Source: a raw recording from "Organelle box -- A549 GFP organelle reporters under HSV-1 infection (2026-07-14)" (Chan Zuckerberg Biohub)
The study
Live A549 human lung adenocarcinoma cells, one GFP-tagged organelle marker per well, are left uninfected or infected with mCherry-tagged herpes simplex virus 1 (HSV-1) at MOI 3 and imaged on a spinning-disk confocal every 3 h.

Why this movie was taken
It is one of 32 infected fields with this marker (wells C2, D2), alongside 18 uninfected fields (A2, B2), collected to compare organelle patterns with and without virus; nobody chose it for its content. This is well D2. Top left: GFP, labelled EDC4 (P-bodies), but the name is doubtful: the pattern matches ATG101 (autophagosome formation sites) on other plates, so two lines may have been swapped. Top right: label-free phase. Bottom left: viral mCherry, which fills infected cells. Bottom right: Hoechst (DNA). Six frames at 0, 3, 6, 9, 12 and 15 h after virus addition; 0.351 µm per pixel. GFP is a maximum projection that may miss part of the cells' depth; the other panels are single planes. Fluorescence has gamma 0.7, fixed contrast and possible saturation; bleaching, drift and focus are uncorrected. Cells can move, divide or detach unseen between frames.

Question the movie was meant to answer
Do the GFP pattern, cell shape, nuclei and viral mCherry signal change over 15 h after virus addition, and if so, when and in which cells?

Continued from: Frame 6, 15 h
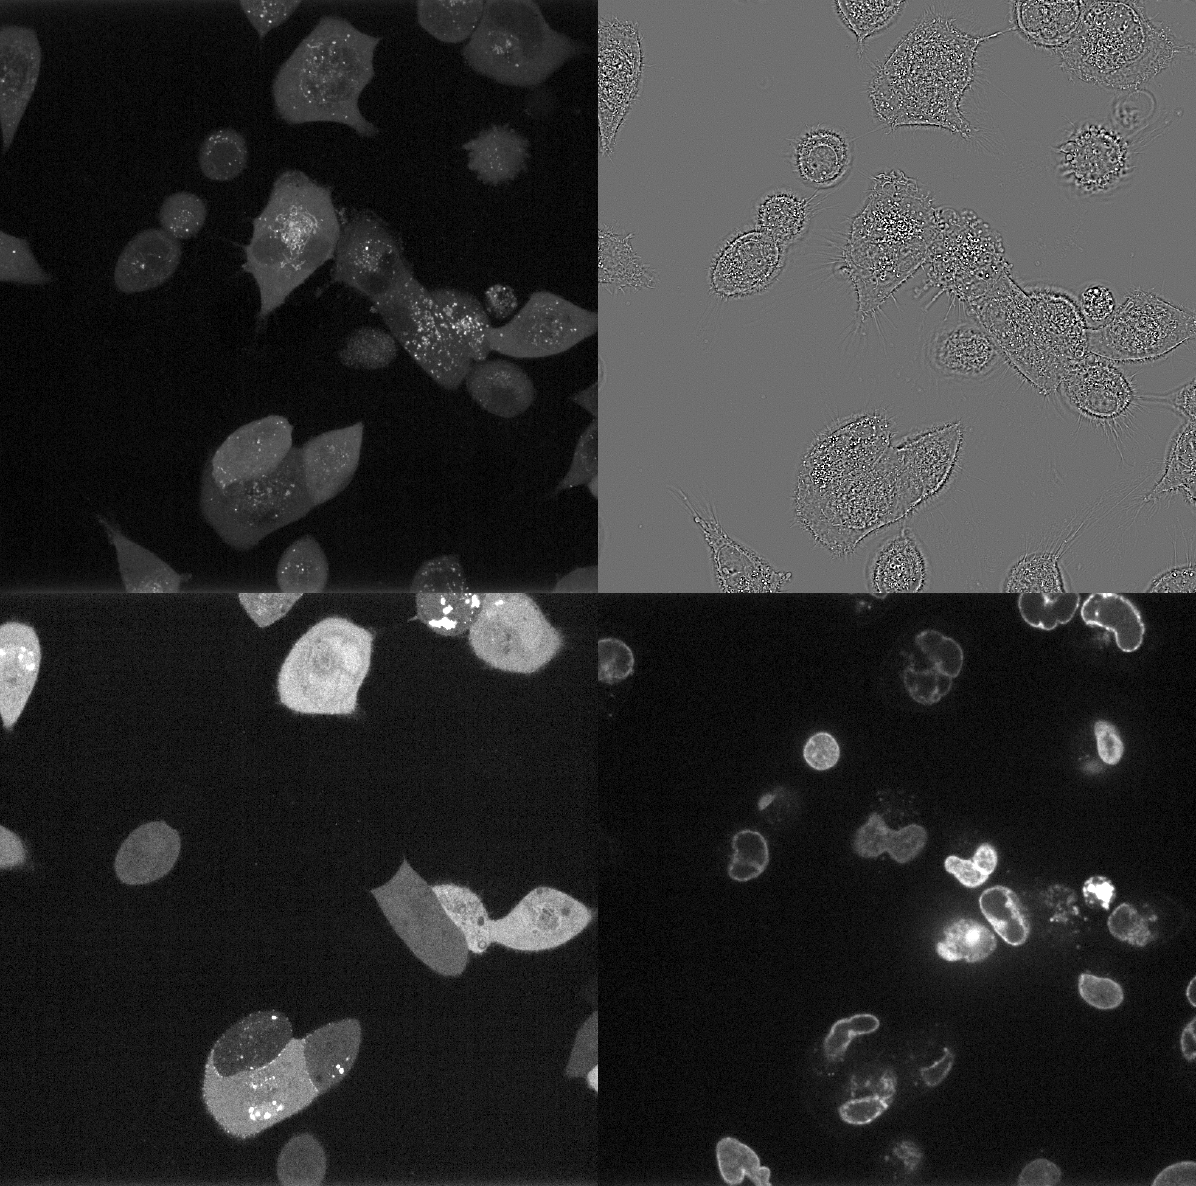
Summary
HSV-1 delivers its genome to the nucleus, where viral genes are expressed and DNA is copied. Here A549 cells go through that programme asynchronously. At 0 h they are spread and joined, with interphase nuclei and no viral mCherry. By 3 h they loosen contacts and retract, still without reporter. At 6 h mCherry appears in a subset, led by an already rounded cell. From 9 to 15 h it rises steeply in many of these cells and appears in new ones, while the left oval cell and the bottom-edge cell change little after 12 h. Staggering probably reflects different genome doses and start times; later spread is also possible. Two top cells probably fuse between 6 and 9 h: their border disappears and unequal GFP and mCherry level out around two nuclei. Other neighbours keep sharp mCherry steps. Chromatin thins to rims and septa, probably displaced by growing viral replication compartments, and a few nuclei become ragged or fragmented, one as early as 6 h. mCherry foci build up in several cells. The GFP-tagged protein dims overall but stays punctate. The two central binucleate cells remain mCherry-negative with filled nuclei.

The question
Largely answered for shape, nuclei and reporter, not for the GFP marker's identity. Viral mCherry is absent at 0 and 3 h, present in some cells by 6 h, and in most of the top, centre-right and lower cells by 15 h. Nuclei change clearly too, with rims convincing by 9 h in the oval cell and top-right cells, and by 12 h in newly positive cells. By 15 h about half the measurable nuclei are hollow (10 of 21), against 1 of 34 and 2 of 27 in two uninfected fields. Shape changes from 3 h: the area covered by cells falls from about 58% of the field to 51% at 3 h and 24% at 15 h, whereas in those uninfected fields it rises from 55 to 58% to about 78%. Retraction therefore accompanies infection at field level, even though several contracting cells never show mCherry, and whether each of those carries virus is unproven. GFP puncta rearrange individually, without a consistent link to mCherry. Overall GFP dimming is not specific to infection: cytosolic signal falls by 37% here and by 15 and 41% in the two uninfected fields, and puncta per cell area change similarly. The frames do not resolve whether the tag is EDC4 or ATG101.

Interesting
1. Chromatin rims accompany barely detectable mCherry at 12 h in three cells, and the upper lower-cluster cell stays dim at 15 h. Nuclear remodelling may be a more sensitive marker of infection than this reporter. Moderately sure; test with ICP4 and ICP8 staining after frequent imaging.

2. Two central binucleate cells stay mCherry-negative, although the right-hand one touches a cell that becomes positive. They may have received no productive genome, silenced it, or resisted infection. Low confidence with two cells; score nuclear number across all fields, then detect viral genomes by FISH.

3. mCherry foci are prominent in some cells with little diffuse signal, such as the top foci-rich cell at 9 h and the upper lower-cluster cell, and dots line that cluster's contacts by 15 h. Material taken up from neighbours, lysosomal protein or aggregates could explain them. The pattern is clear, its cause uncertain; test with LAMP1 and capsid staining, and mix infected cells with differently labelled uninfected ones.

